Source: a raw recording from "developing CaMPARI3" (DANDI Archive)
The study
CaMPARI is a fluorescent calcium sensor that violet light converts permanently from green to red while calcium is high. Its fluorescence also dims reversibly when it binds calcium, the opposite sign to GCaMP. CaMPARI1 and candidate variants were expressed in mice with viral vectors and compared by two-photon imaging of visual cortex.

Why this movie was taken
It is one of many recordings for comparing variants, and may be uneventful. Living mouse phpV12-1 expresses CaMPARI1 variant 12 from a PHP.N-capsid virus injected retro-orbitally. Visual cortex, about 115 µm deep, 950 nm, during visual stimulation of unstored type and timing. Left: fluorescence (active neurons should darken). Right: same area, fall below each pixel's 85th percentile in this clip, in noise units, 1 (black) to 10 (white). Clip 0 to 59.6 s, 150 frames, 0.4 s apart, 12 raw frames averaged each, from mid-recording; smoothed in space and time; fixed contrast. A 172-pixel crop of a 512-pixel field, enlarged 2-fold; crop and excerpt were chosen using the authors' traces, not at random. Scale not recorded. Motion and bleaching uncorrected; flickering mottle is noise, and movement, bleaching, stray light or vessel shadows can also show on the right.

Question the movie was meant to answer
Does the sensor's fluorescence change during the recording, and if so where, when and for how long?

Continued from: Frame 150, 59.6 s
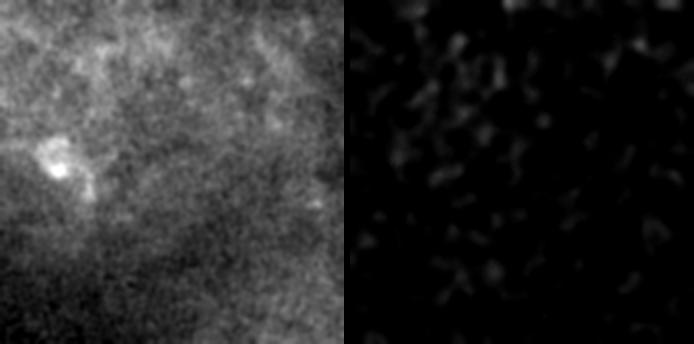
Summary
Spiking lets calcium into a neuron, where it binds variant 12's calmodulin and dims the sensor; pumps and buffers then remove calcium and brightness returns. One neuron in superficial visual cortex followed this pattern in five candidate episodes. Relative to surrounding tissue, its soma fell by about 16% at 3.6 s, 15% at 26.8 s, 22% at 35.2 s, 11% at 42.8 s and 10% at 46.8 s. The third was deepest, with the whole soma dimming quickly from 33.6 s and recovering over about 2 s from 35.6 s, as burst-driven entry and slower clearance would produce. The first left a shallow tail until about 9 s. The event at 46.8 s was uneven, its upper half brightening while the lower was still dim, so movement contributed; the small fall at 56.0 s was movement. Sideways displacement stayed below 2% of the soma's width, too little to dim the whole cell in the deeper episodes. The surrounding neuropil dimmed weakly, together with sensor-poor tissue, in every episode, which suggests shared focus or light as well as possible activity. The neuron returned near its brightest between episodes, so bleaching was slight.

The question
The movie answers largely yes. The sensor's fluorescence changes in one soma, which dims repeatedly for about 2 to 4 s and recovers, best shown at 33.6 to 37.6 s, then at 25.6 to 30 s and 2 to 4.8 s, and less securely at 42 to 45 and 46 to 48 s. Full recovery by about 32 and 50 s rules out bleaching as the main cause. No other cell shows a convincing response, although the crop was selected from the traces and cannot say how common responses are. Calcium is the likelier cause of the three deepest falls, since both halves of the soma dim and sideways shift is too small; a change in depth is not excluded. Without stimulus times, no episode can be linked to vision.

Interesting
First, the adjacent forked structure stayed bright as the soma dimmed at 34.0–34.4 s, then dimmed by 10 to 20% about 1 s after the soma's trough. It dimmed with the soma in the first episode and more on its own at 29.2 s. It may belong to another cell, or be a process moving in and out of focus; confidence in either is low. A fine depth stack or single-cell labelling would show whether they connect.

Second, the lower soma scored highest mainly because it is brightest, for in the second and third episodes both halves lost similar shares at the trough. It still recovered several tenths of a second later. An overlapping bright structure or a small depth shift is likelier than lasting local calcium; confidence in a true calcium difference is low. Fractional changes with a calcium-insensitive fluorophore in the same cell would separate these.

Third, weak dimming of surrounding tissue accompanied the soma episodes, yet similar tissue dimming near 56 s brought almost no extra fall in the soma. Shared dimming alone therefore does not explain the deeper episodes. Arousal or locomotion could both activate the neuron and change brain position or blood flow; confidence is low. Recording running, pupil size and vessel diameter, with and without visual stimuli, would test this.

